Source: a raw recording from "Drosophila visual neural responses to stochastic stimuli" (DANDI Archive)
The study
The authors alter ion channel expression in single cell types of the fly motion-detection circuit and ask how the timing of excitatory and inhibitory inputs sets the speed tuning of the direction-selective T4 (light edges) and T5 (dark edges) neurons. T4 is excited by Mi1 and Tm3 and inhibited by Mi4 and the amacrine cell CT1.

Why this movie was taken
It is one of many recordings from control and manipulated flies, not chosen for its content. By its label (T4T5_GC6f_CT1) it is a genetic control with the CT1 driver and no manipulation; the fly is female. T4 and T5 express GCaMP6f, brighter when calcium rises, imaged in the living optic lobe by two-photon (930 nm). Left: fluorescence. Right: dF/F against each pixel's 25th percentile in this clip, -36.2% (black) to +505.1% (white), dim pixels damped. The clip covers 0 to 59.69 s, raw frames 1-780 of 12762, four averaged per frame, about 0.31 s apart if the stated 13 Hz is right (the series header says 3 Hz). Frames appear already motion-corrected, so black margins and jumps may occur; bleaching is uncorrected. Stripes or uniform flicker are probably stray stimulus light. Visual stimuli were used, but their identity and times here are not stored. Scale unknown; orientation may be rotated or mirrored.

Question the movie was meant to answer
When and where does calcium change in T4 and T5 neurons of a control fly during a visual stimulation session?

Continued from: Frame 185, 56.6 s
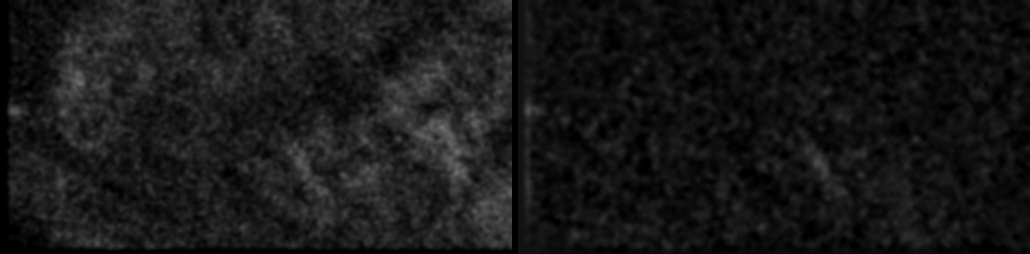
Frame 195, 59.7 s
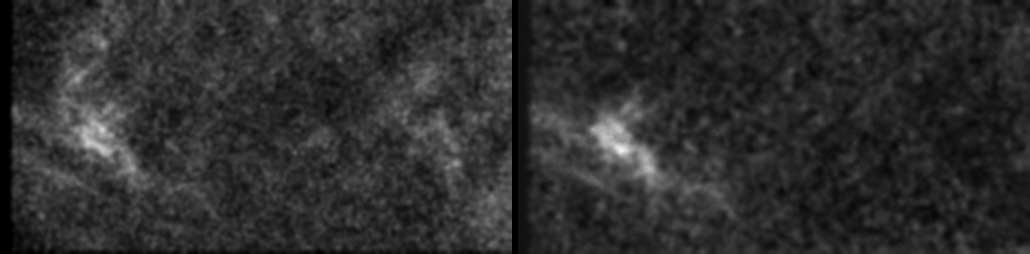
A new bout of T4/T5 activity begins just as the clip ends. By 59.7 s a compact, branching group in the band further from the oblique strip is strongly active, having been at baseline at 59.4 s. It occupies the place where the first wave began at 10.8–11.1 s, and thin processes beside and beyond it also gain calcium again, probably axons or branches of the same or neighbouring cells. So large a rise in both signals, at a site that responded before, indicates real calcium entry after strong depolarisation.

Weaker signals come first: at 58.8 s a thin process in the opposite band and a diffuse patch between the bands rise faintly, and corner tissue brightens through 59.1 s, then falls. They may be earlier steps of the same stimulus pass, but they are too scattered to show a handover.

The oblique strip loses its weak dF/F by 58.2 s, before the main response, as its counterpart did at 33.8 s. The background light climbs steadily from about 56.3 s to about 42% dF/F, the level it had reached when the first wave began. The display is therefore probably brightening in the same way, and a repeat of the first pass may be starting, though the clip ends before any handover.

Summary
T4 and T5 neurons compare excitation with spatially offset inhibition, so edges moving in a preferred direction depolarise them most. Voltage-gated channels then admit calcium, which GCaMP6f reports with a lag. Here the neurons rested near baseline for most of the first 10 s. Calcium then crossed the tissue in four waves, each passing through successive neurite groups that rose and fell within about a second. The first (10.8–13.5 s) and second (23.4–26.2 s) ran from one labelled band to the other; the third (34.2–36.3 s) and fourth (46.2–48.3 s) ran in the reverse order. This probably reflects edges crossing neighbouring receptive fields. A fixed group was active for about five seconds, from 40.3 to 46 s, between waves. At 59.7 s the group that began the first wave became strongly active again. Between waves calcium returned to near baseline, as expected when drive stops and calcium is cleared.

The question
Largely answered for when and where. Four travelling bouts are clear, and they follow the stray screen light, which adds evenly to all tissue: it rises around the first and third waves and at 59.7 s, and falls around the second and fourth. Other control flies show strong activity at nearly the same session times (about 12 and 34 s in all four examined, near 47 s in two), and in two of them the stray-light curve is almost identical. The bouts are therefore very probably visually evoked by a fixed programme. Without stimulus records, the movie cannot give motion direction in the visual field, speed or contrast. Polarity, and so T4 or T5, is inferred from stray light only. Layers cannot be assigned, and focal shifts keep weak changes uncertain. All times depend on the 13 Hz rate.

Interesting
First, waves that run in the same order share tissue although the screen light changes in opposite ways: about 80% of the second wave's area lay within the first, and about 70% of the fourth's within the third, but the second and fourth shared only about a tenth. T4 and T5 cells of one subtype end in the same lobula plate layer (PMC6361130), so light and dark edges moving the same way would do this. The pattern is fairly clear, the cause is inferred. Align waves to logged stimuli and label T4, T5 and layers separately.

Second, one group stayed active for about five seconds while the screen seemed bright and steady. The same site flashed during the first wave, so drift is unlikely. Slow, repeated or static local drive, or weaker inhibition of those cells, could explain it. Confidence is moderate. Vary edge speed and hold static frames while tracking the same terminals.

Third, a thin oblique process lit up weakly both before the third wave and before 59.7 s. It may be an early-responding cell, seen just as the screen begins to brighten. Confidence is low, since focus may contribute. Record screen light with a photodiode and image several planes.

